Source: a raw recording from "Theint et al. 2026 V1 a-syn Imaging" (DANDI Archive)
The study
Lewy body dementias involve alpha-synuclein aggregates in cortical neurons and impaired visual perception. The authors inject primary visual cortex (V1) of Thy1-jRGECO1a mice with alpha-synuclein pre-formed fibrils, which seed aggregates, or a control solution, then image the awake mice through a cranial window over the following months.

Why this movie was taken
It is one of many recordings of spontaneous or grating-evoked activity. Here mouse 899, awake and head-fixed, faces a black screen 6 months after injection; the file does not say whether fibrils or control were injected. Upper layers of V1 are imaged. jRGECO1a is a red calcium indicator that brightens when neurons and their processes fire; it does not report aggregates. Left: fluorescence. Right: the same field as rise above each pixel's 30th percentile in this clip, 0% (black) to +66% (white), smoothed; faint flickering grain is photon noise. Pixels 1.1 µm. The 59.6 s clip (150 frames, about 0.4 s apart) is an excerpt of a longer 10 Hz recording, four raw frames averaged per frame, so brief events are blurred. Frames are rigidly aligned; motion in depth and bleaching are uncorrected. No stimulus events are recorded.

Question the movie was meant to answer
Which cells or processes, if any, show spontaneous calcium activity, when and how often, and does activity differ between fibril-injected and control mice over time?

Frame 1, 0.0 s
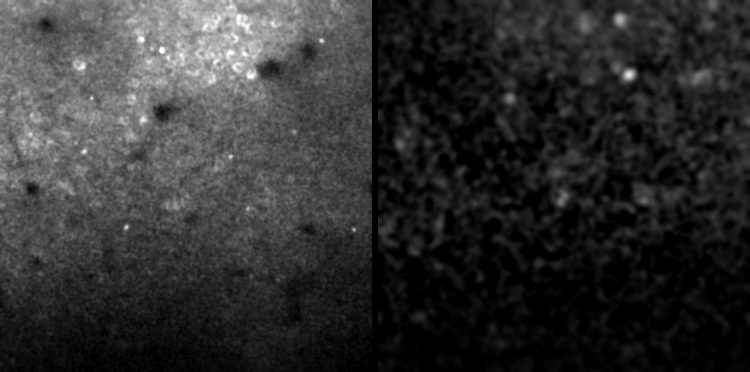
This is upper-layer visual cortex in an awake mouse, where Thy1-driven jRGECO1a labels mainly excitatory pyramidal neurons. When such a neuron fires, voltage-gated channels admit calcium, the indicator binds it and brightens, and the signal falls as pumps and buffers clear the calcium. In V1 of anaesthetised Thy1-jRGECO1a mice that fall is fast, with a half-decay of about 0.11-0.18 s after visual responses [PMC6181368], so a brief burst may fill only a frame or two here. Many cell bodies appear as rings because the indicator is largely excluded from the nucleus. They crowd into one patch, while the hazier areas are probably neuropil, the mesh of dendrites and axons. The dark spots among them are probably blood vessels, which lack indicator and absorb light. The small steady-looking bright points could be jRGECO1a trapped in lysosomes, where it responds poorly to calcium [PMC4846379], or processes; they can't be read as alpha-synuclein aggregates.

With a black screen, any firing should reflect ongoing cortical input and behavioural state. The study asks whether seeded aggregates alter that activity, but this animal's treatment is unknown.

Activity is now sparse. One soma bordering a vessel at the edge of the crowded patch is well above its baseline, another within the patch is moderately raised, and a few others are faintly raised. These cells probably fired just before or during this frame, though their onsets are unseen. Most neighbours are quiet, with no field-wide neuropil rise. The dim far side has too little signal to call silent.

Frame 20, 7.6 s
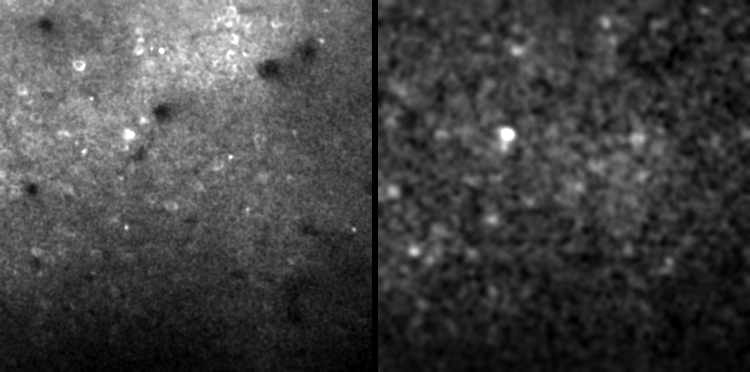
Spontaneous firing is passing among different neurons, and some of them fire again within seconds. The vessel-bordering soma fell to near baseline by 1.2 s and rose again from 2.4 to 3.2 s, together with a soma below another vessel and a few cells beyond the patch. Most had faded by 4.0 s, which fits calcium clearance after short bursts. One patch neuron rose repeatedly, near 2.4, 4.4 and 6.8 s, and a different one was active from 4.4 to 5.2 s.

Now the soma below the second vessel shows its second event, about 5 s after its first and of similar size. The short extension beside it could be a proximal dendrite or a neighbour. The shared rise at 2.4 s suggests common input, but one coincidence doesn't establish it.

The neuropil is meanwhile swinging across the whole field: about 13% above its usual level at 0.4 s, 16% below it at 2.0 s, and 12-15% above it at several moments from 4.4 s to now. Changing network input or arousal could do this. A compact body above a vessel stands out from 1.2 to 2.0 s, with other structures changing around it, so a small depth shift probably accompanies that dip.

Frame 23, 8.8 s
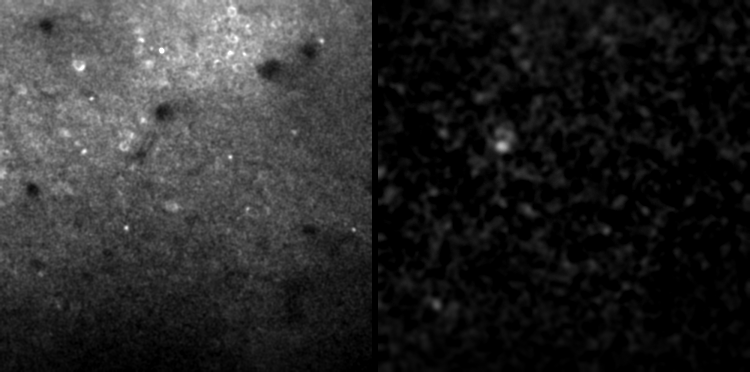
The local burst is ending, and firing passed briefly to several neurons in the crowded patch. At 8.0 s a few patch somata rose while the soma below the vessel was already fading and the diffuse neuropil signal had dropped. Their rise against a falling background favours real, cell-specific firing, probably short bursts under partly shared input. By 8.4 s most were near baseline, as calcium was presumably pumped out and buffered.

At 8.8 s a compact signal appears beside the lower edge of the previously active soma, where a second ring is now visible. The "extension" noted at 7.6 s is therefore more likely a neighbouring soma than a dendrite. This neighbour may have just fired, but the first soma also shows as a faint ring, so a small depth shift could have brought both into focus and may have exaggerated the preceding dip. The rest of the population is quiet, with no coordinated wave.

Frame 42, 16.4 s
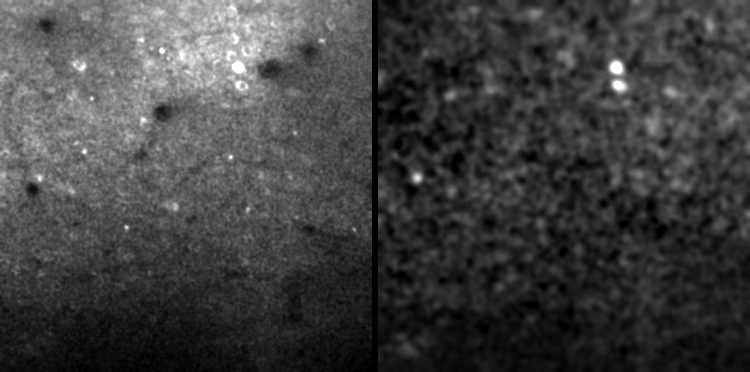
The patch has gone from near silence to its strongest local firing so far. Two neighbouring pyramidal neurons, at baseline at 15.6 s, are already raised at 16.0 s: the one farther from the patch's lower edge is at its peak then, and its neighbour peaks now, so each probably fired a burst, perhaps with a slight lag. A third soma beside a distant vessel rises over the same two frames, which suggests shared input, although averaging blurs the order within each frame and nothing here shows whether the neighbours are connected.

The neuropil is also raised across much of the field, about 11% above its usual level after being 8% below it at 15.6 s, perhaps from increased network input or arousal. Some rings and vessel outlines have changed, so a depth shift may contribute, but it would hardly explain such large, cell-confined rises.

Before this, firing was sparse and kept changing cells: a soma beside the vessel below the patch rose at 9.6 s, a patch-edge neuron lit up at 12.8 s and was dim by 14.0 s, when an elongated signal and a spot in the dim far side appeared. That spot probably marks an active cell there. The whole field dipped deeply at 13.6 s and was quiet again by 15.2 s, so activity looks intermittent rather than steady.

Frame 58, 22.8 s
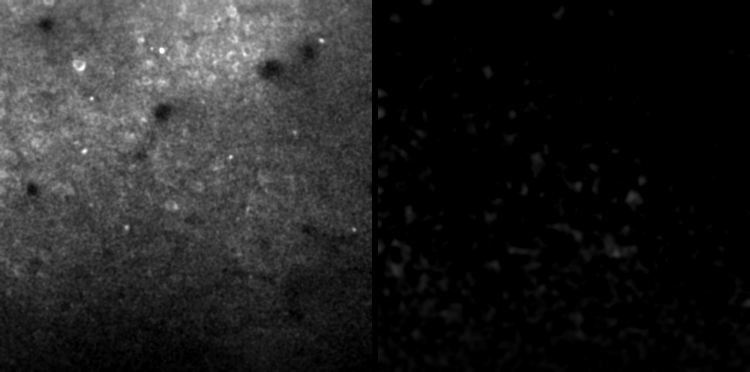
Firing moved off the neighbouring pair and recruited a scattered set of neurons before the field dimmed. Both cells were near baseline by 17.6 s, consistent with calcium clearance after brief bursts without sustained firing. A soma at the patch's far edge had risen by then and was stronger at 18.4 s, so it probably kept firing or fired again. At 18.4 s several separate somata beyond the patch joined it while the neuropil was about 19% above its usual level, suggesting a loosely shared increase in network input or arousal. By 19.6 s that activity had faded, but at 20.0 s the neuropil rebounded and a patch neuron near the large vessel became the strongest cell, fading within about 0.8 s as calcium was cleared. A different, weaker set was raised at 20.8 s, with only faint patch signals at 21.6 s.

At 22.8 s no soma stands out and nearly the whole field is about 12% below its usual level. A few patch rings have changed outline, so a small depth shift is possible, but the patch's overall ring pattern is preserved. The dim spell therefore fits reduced neuropil activity at least as well as movement, although it still can't be read simply as silence.

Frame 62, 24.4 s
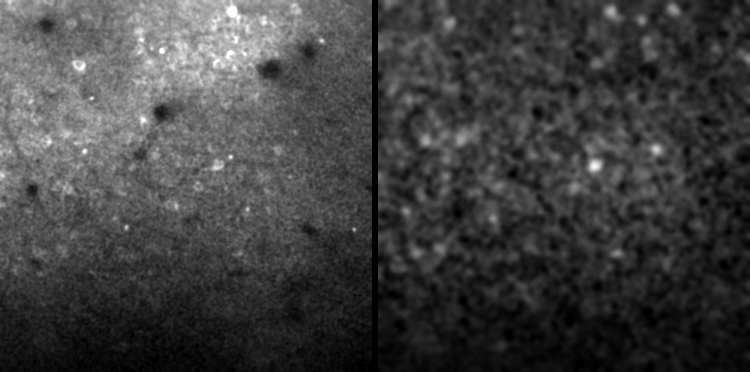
The network is coming out of its quiet, dim spell into a broad rise in activity, with firing in scattered pyramidal neurons on top. The dip deepened at 23.2 s, began to lift at 23.6 s, and by 24.4 s the neuropil was about 11% above its usual level across most of the field. A soma at the outer edge of the crowded patch had brightened by 24.0 s and stays bright. By 24.4 s a soma well beyond the patch has risen most strongly, with a weaker one nearby and several others elsewhere, so recruitment spans a few hundred milliseconds without an obvious travelling wave.

This pattern fits a shared increase in synaptic input or arousal that drives only some cells to burst. Patch rings look clearer mainly because the whole field is brighter: their pattern has barely changed since the dip, so a return in depth isn't needed to explain the recovery. The strongest cell-confined rises are the most convincing as firing, although a soma coming into focus could look similar.

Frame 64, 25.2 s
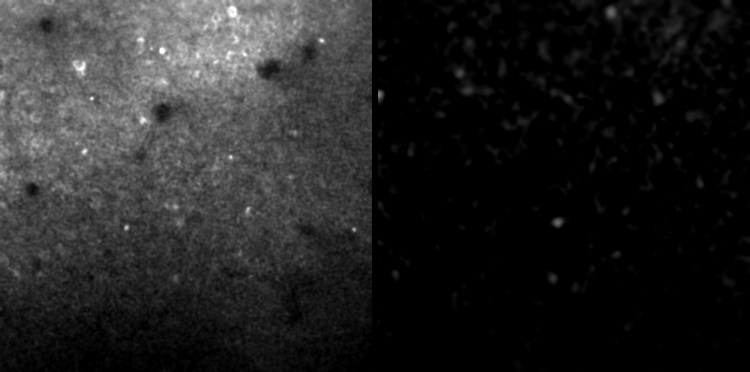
The broad activation ends within 0.8 s, and its cells don't all follow the same course. At 24.8 s the patch-edge pyramidal neuron reached its strongest signal yet while the neuropil was already falling, which favours a real burst, probably with added spikes. By 25.2 s it has dropped to a weak residual, while the soma well beyond the patch was fading at 24.8 s and is now gone. Calcium extrusion and buffering after brief bursts could account for part of both declines.

Most of the field is now back below its usual level. Waning shared input may contribute, but the ring of that distant soma has vanished and several patch rings have weakened, so tissue has probably shifted in depth again. The neighbour under the soma below the vessel reappears with only a slight rise, which makes focus a likelier explanation for its 8.8 s signal than firing. One new compact signal beyond the patch could be a firing cell or one moving into focus.

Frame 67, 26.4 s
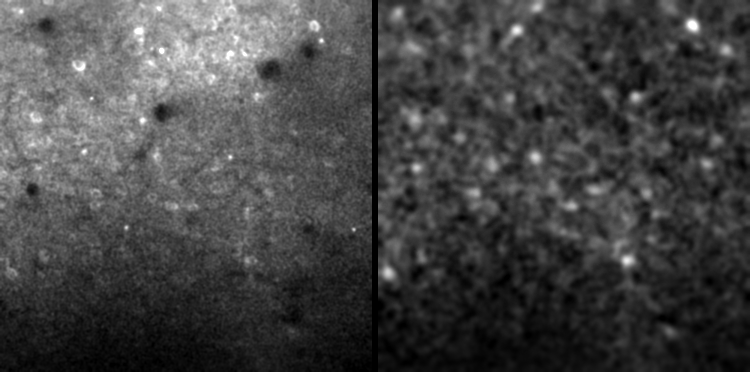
The network swings back into a broad activation about 2 s after the last, but different cells lead. The field is still low at 25.6 s; the neuropil rises nearly everywhere at 26.0 s and further at 26.4 s, when many scattered somata stand out. The strongest is a ring-shaped soma beside a vessel beyond the crowded patch, followed by one in the dim region with a faint line running past it, perhaps a process. The patch-edge neuron that led at 24.8 s doesn't rejoin. A shared increase in synaptic input or arousal, with different cells reaching threshold, would fit.

Tissue movement also plays a part: a compact body above the vessel below the patch stood out at 25.6 s, together with other structures, and is fading by 26.4 s, so the focal plane probably shifted during the dip and came back. The patch's ring pattern otherwise matches its usual one now, and its rings look clearer largely because the field is brighter. The compact signal at 25.2 s is weak by 25.6 s, so it was either brief firing or a cell passing through focus.

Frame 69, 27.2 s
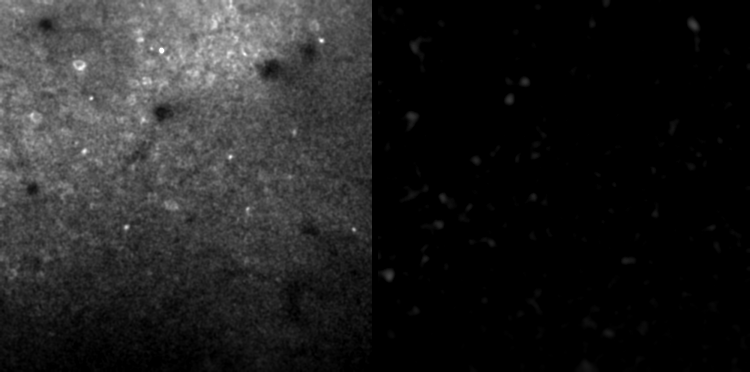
The broad activation collapses within 0.8 s, the second time in this stretch that a field-wide rise has been followed by a rapid drop. The neuropil has largely fallen by 26.8 s, while the ring-shaped soma beside the vessel is still well above baseline; it fades to a weak residual only at 27.2 s. That lag behind its surroundings favours a real burst in this neuron, with calcium then being pumped out and buffered. The dim-region soma halves by 26.8 s and is nearly gone by 27.2 s, the course expected of a briefer burst.

Nearly the whole field is now about 13% below its usual level. The patch's ring pattern still matches its average, so the fall need not come from a depth shift; waning neuropil activity would dim the whole field in this way, while local ring changes could still reflect small movement. The few faint somata left are too weak to count as new firing.

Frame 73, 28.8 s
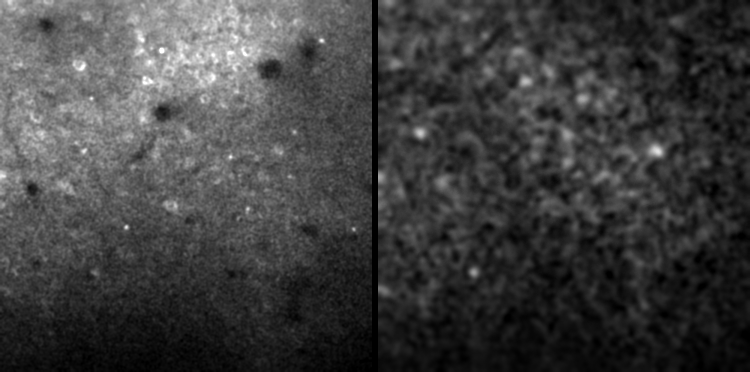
The network enters its third broad rise in a few seconds, following the peaks near 24.4 and 26.4 s. Earlier rises came at uneven gaps, so three peaks roughly 2 s apart need not be a rhythm. The field bottoms out at 27.6 s, about 17% below its usual level, when almost nothing is above baseline. By 28.0 s the neuropil is lifting slightly more on the side away from the large vessel-side ring; the rest follows by 28.4 s, and by 28.8 s the first side is easing. This could be activity spreading across cortex, but uneven tissue movement would give the same order.

Firing in single cells is sparser than the diffuse rise. A soma at the patch's lower edge, also active at 18.4 s, leads at 28.4 s and weakens by 28.8 s, while a compact soma beyond the patch keeps brightening, probably from added spikes. Isolated cells elsewhere join only at 28.8 s. Shared synaptic input or arousal could do this. The tissue's texture departs briefly from its usual pattern at 28.0 s but is back to normal by 28.8 s, so refocusing probably contributes little to the peak.

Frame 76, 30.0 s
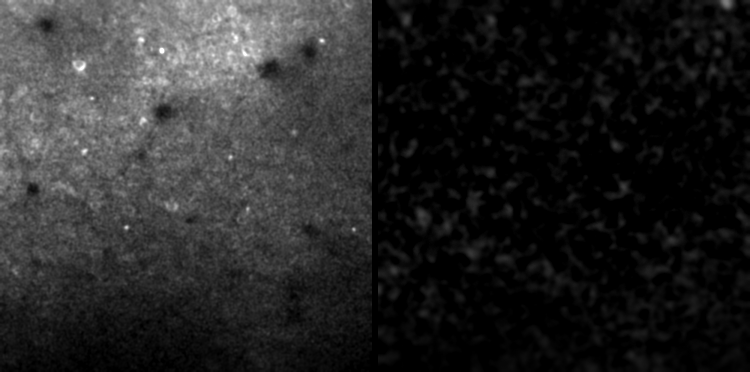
The third broad activation dies away over about 1.2 s, more gradually than the two collapses before it, and firing passes to another neuron on the way down. At 29.2 s the compact soma beyond the patch is fading, while a soma well beyond the patch, near baseline at 28.8 s, becomes the strongest signal. Its rise against slightly falling neuropil favours a real burst. By 29.6 s it is a weak residual, consistent with few spikes and rapid calcium clearance, though a brief pass through focus remains possible.

A patch-edge soma stands out at 29.6 s, but its ring dims and sharpens along with its signal, so refocusing may explain that change better than renewed firing.

By 30.0 s that ring is gone, others have changed shape, and nearly the whole field is at or below its usual level. Waning input and a depth shift probably combine in this trough, about 2.4 s after the last. Only a soma-sized signal at the field's margin stands out, perhaps a new burst.

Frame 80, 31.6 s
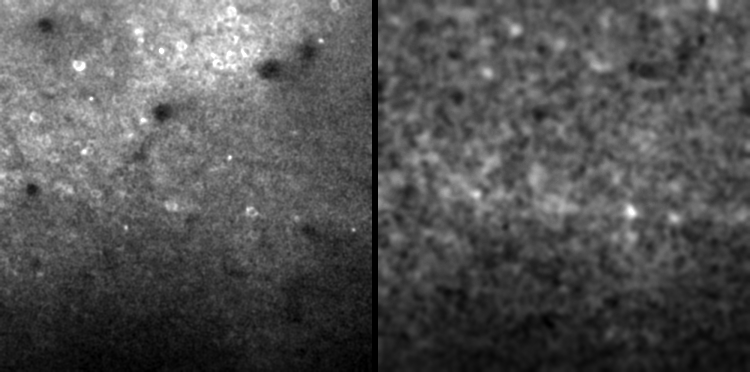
The network climbs out of its trough in two steps, with different pyramidal neurons leading each. The neuropil starts to lift at 30.4 s, first away from the crowded patch. By 30.8 s it is about 10% above its usual level and a patch-edge soma leads strongly, joined by a pair of patch cells beside a vessel and another soma outside the patch. The leader has largely faded by 31.2 s, but the outside soma stays raised to 31.6 s through a dip in its surroundings, which favours a burst with slow calcium clearance or added spikes.

At 31.2 s a soma at the field margin brightens, apparently next to the one seen at 30.0 s. The neuropil then rises almost everywhere by 31.6 s, to about 23% above its usual level and most of all towards the dim side, and a ring-shaped soma well beyond the patch becomes strongest. Shared input or arousal could drive this. That soma's ring newly appears, so it may partly have come into focus, but the patch's ring pattern is unchanged, which makes refocusing a weak explanation for the field-wide rise. The stepped rise, fullest about 3 s after the last peak, weakens the idea of a regular 2 s rhythm.

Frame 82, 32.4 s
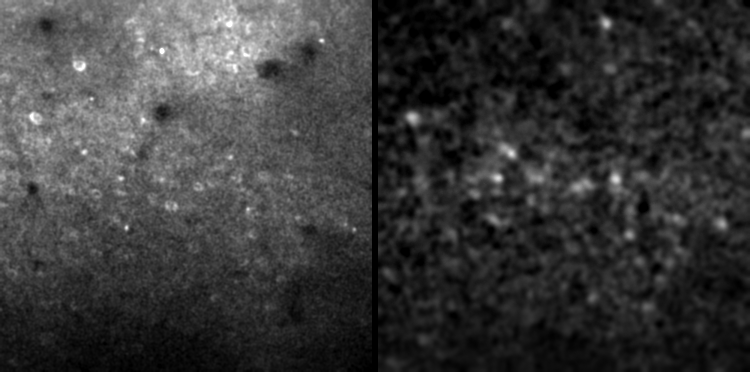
The network's activation breaks from a diffuse rise into sharp, cell-confined firing and then starts to subside. At 32.0 s the neuropil is still near its peak, about 19% above its usual level, and at least six compact, soma-sized signals rise strongly together, mostly in a belt between the crowded patch and the dim region, with one further into the dim side. Their simultaneous rise on a barely changing background favours near-synchronous bursts under shared input. Several rings appear with them, so part of this belt may have moved into focus.

By 32.4 s the strongest of these cells have largely faded. One keeps a faint ring while its signal drops, which fits calcium clearance better than loss of focus alone. Two smaller compact signals persist. A soma well outside the patch, at the opposite margin from the dim region's active cell, brightens as the neuropil falls, so it probably fired late. Most of the field is still about 6% above its usual level, and more towards the dim side, so the broad activation has weakened rather than ended.

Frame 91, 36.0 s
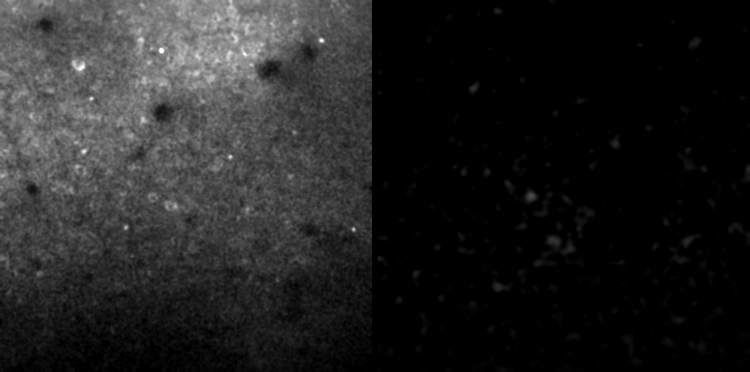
The network's activity flares once more, falls into one of its deepest troughs, then briefly recovers. At 32.8 s the soma at the field margin peaks, and cells in the belt, near the patch and beside a vessel rise too. The vessel-side soma is strongest at 33.2 s, as the neuropil falls, which favours a real burst. The margin soma's ring stays faintly visible at 33.6 and 34.4 s as its signal fades, which fits calcium clearance. At 33.6 s a different compact body, between that vessel and the patch, stands out against the fallen neuropil. It was also prominent in the dips near 1.6, 13.2 and 25.6 s, with other structures changing around it, so it more likely comes into focus than fires.

By 34.4 s almost nothing exceeds baseline and the field is about 20% below its usual level, perhaps through waning input plus that depth shift. The neuropil lifts from 34.8 s, least around the crowded patch, and at 35.2 s a belt soma active at 32.8 s rises much more strongly. The adjoining ring barely changes, so a second burst is likelier than refocusing. By 36.0 s the neuropil has dropped again, and that soma keeps its ring with only a weak residual, as expected if calcium is being cleared.

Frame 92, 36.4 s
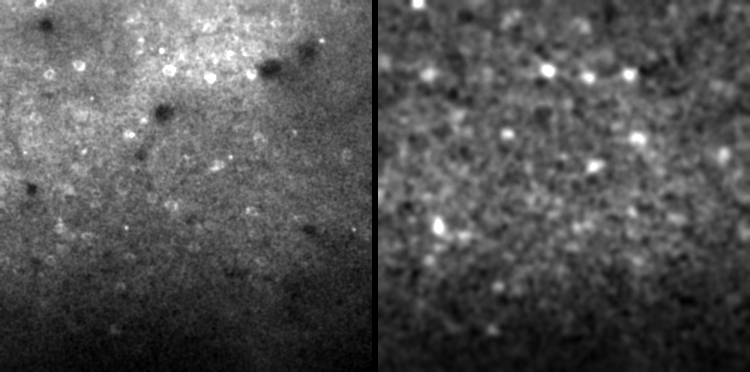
The network jumps from its trough into one of its broadest activations within a single 0.4 s step. The neuropil rises almost everywhere, from about 13% below to 23% above its usual level, and about eight scattered pyramidal somata stand far above it. Three lie in a row along the lower edge of the crowded patch, the last beside a vessel; others are near the vessel below the patch, in the open tissue beyond it and at the margins. Near-simultaneous recruitment over such distances would fit shared synaptic input or arousal pushing many cells into bursts, but averaging hides any firing order.

Focus also changed. Even away from the bright cells, the tissue's texture departs more from its usual pattern than at any earlier moment: some patch rings are replaced by others, and a few small bright points, which shouldn't follow firing, dim. The belt soma that led at 35.2 s also loses its faint ring. A depth shift therefore probably contributes, and some bright somata may simply have come into focus. A large ring near the margin stays visible with little rise, so refocusing alone need not make a soma stand out.

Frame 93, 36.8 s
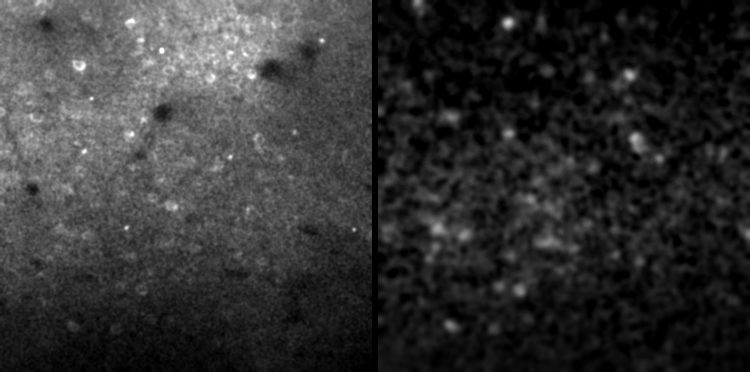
The broad activation collapses within 0.4 s, through fast calcium clearance and probably a return of the tissue to its earlier depth. The neuropil falls almost everywhere, most completely around the crowded patch, where it is back at its usual level. The strongest cell of the row along the patch drops to about a quarter of its rise yet keeps a faint ring. That is no faster than clearance allows in these mice, where jRGECO1a signals can halve in under 0.2 s [PMC6181368], so it favours a real, brief burst. Meanwhile the tissue's texture goes back to its usual pattern and some small bright points recover, so movement probably also shaped the peak.

Other somata look like cells that fired. The soma at the vessel end of the row and the one near the vessel below the patch keep visible cell bodies with weaker signals, as expected if calcium is being pumped out after bursts. The cell beyond the patch changes shape as it fades, so a neighbour may be mixed in.

A soma outside the patch and two in the dim region become more prominent, but their rings newly appear or sharpen, so refocusing could explain them. The large ring near the margin sharpens with no rise, showing again that a clear outline isn't evidence of firing.

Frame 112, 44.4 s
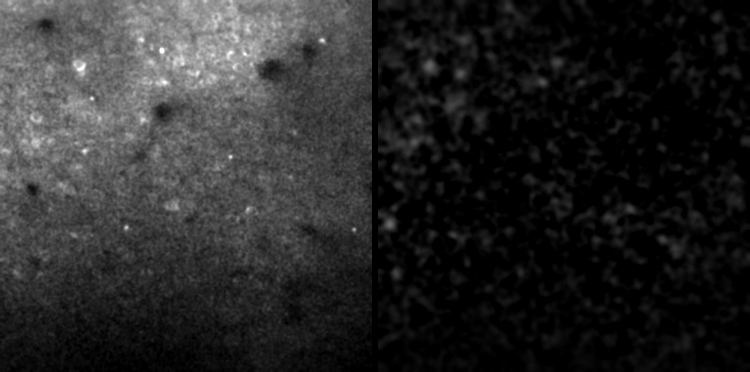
The network falls to another trough, mounts one more broad activation, then quiets, with one pyramidal neuron active twice. At 38.0 s the soma near the vessel below the patch is still weakly raised, joined by two others in a row. At 38.4 s the soma at the patch's lower edge that led at 28.4 s becomes by far the strongest, on modest neuropil, and fades by 39.2 s, when almost everything is at or below baseline.

From 40.0 s the neuropil rises nearly everywhere, peaking at 40.8 s about 14% above its usual level, and several somata inside and outside the crowded patch stand far above it, as shared input or arousal could produce. A thin vessel also darkens, so refocusing or vessel dilation may contribute.

The strongest cell, well outside the patch, is still raised at 41.2 s after the neuropil has collapsed, is near baseline at 41.6-42.0 s, and is bright again from 42.4 to 43.2 s, at least as strongly as before. The neuropil is then close to its usual level and its former partners are mostly quiet, though a few other cells are raised at 42.4 s. This second rise, sustained for about a second, favours a separate burst or train of spikes. By 43.6 s its signal has dropped steeply and by 44.4 s it is gone, as expected from calcium clearance.

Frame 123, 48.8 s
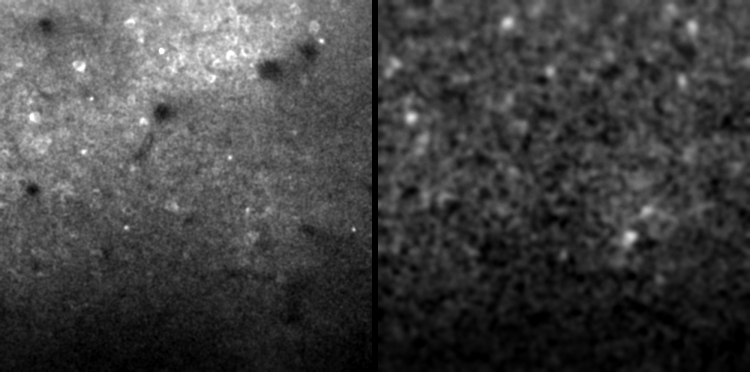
The network alternates between broad rises at 44.8-45.6, 47.2 and 48.4-48.8 s and near-complete dips, with different pyramidal neurons prominent each time. At 44.8 s the texture changes abruptly and the compact body above the vessel reappears among several bright spots, so a depth shift colours that onset. At 45.2 s somata near the patch's vessel and outer edge and a cluster outside the patch are raised, and at 45.6 s a soma in the open tissue below the patch becomes one of the strongest. The outer-edge soma remains strong at 46.0 and 46.4 s against collapsed neuropil, which favours a real burst; it is quiet at 47.2 s and raised again at 48.8 s. A soma bordering the dim region leads at 47.2 s, fades by 47.6 s and is raised again at 48.4 s, so it probably fired twice.

Another soma outside the patch appears at 46.0 and 48.0 s but not during the intervening rise, so it may enter focus in the dips. At 48.8 s a neighbour of the dim-border cell and another outside soma become prominent. The small bright points don't dim now and the wider texture is near its usual pattern, so this rise is better explained by shared input or arousal than the one at 36.4 s was, although movement may still contribute.

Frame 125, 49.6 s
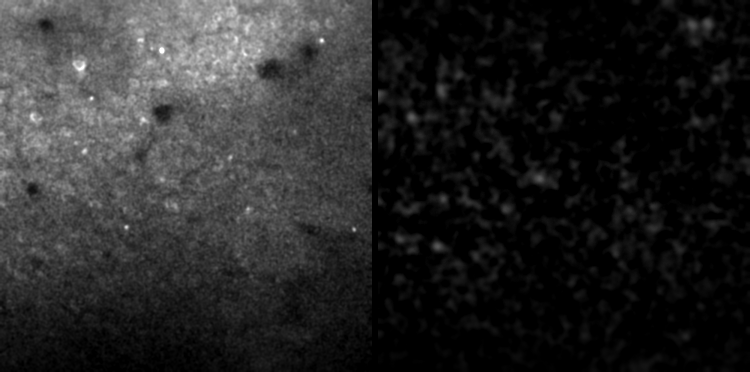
The third broad rise of this stretch collapses within 0.8 s, but a few pyramidal neurons brighten on the way down. At 49.2 s the neuropil is already falling, yet a soma in the open tissue beyond the thin vessel, unremarkable at 48.8 s, becomes one of the strongest signals. An adjacent pair at the patch's outer edge also stands out: one was already raised at 48.8 s and the other is new. Their signals against a sinking background favour late bursts, although the open-tissue soma's outline newly appears, so it may partly have come into focus.

By 49.6 s these cells keep only weak residuals, as expected if calcium is being pumped out and buffered. The outside soma active at 48.8 s likewise fades stepwise while its ring stays visible, which fits clearance. The dim-border pair instead loses its outlines along with its signal and a dark vessel in the dim region fades from view, so some local shift in depth is possible. The crowded patch keeps its usual ring pattern, however, so movement isn't needed to explain a field only about 6% below its usual level.

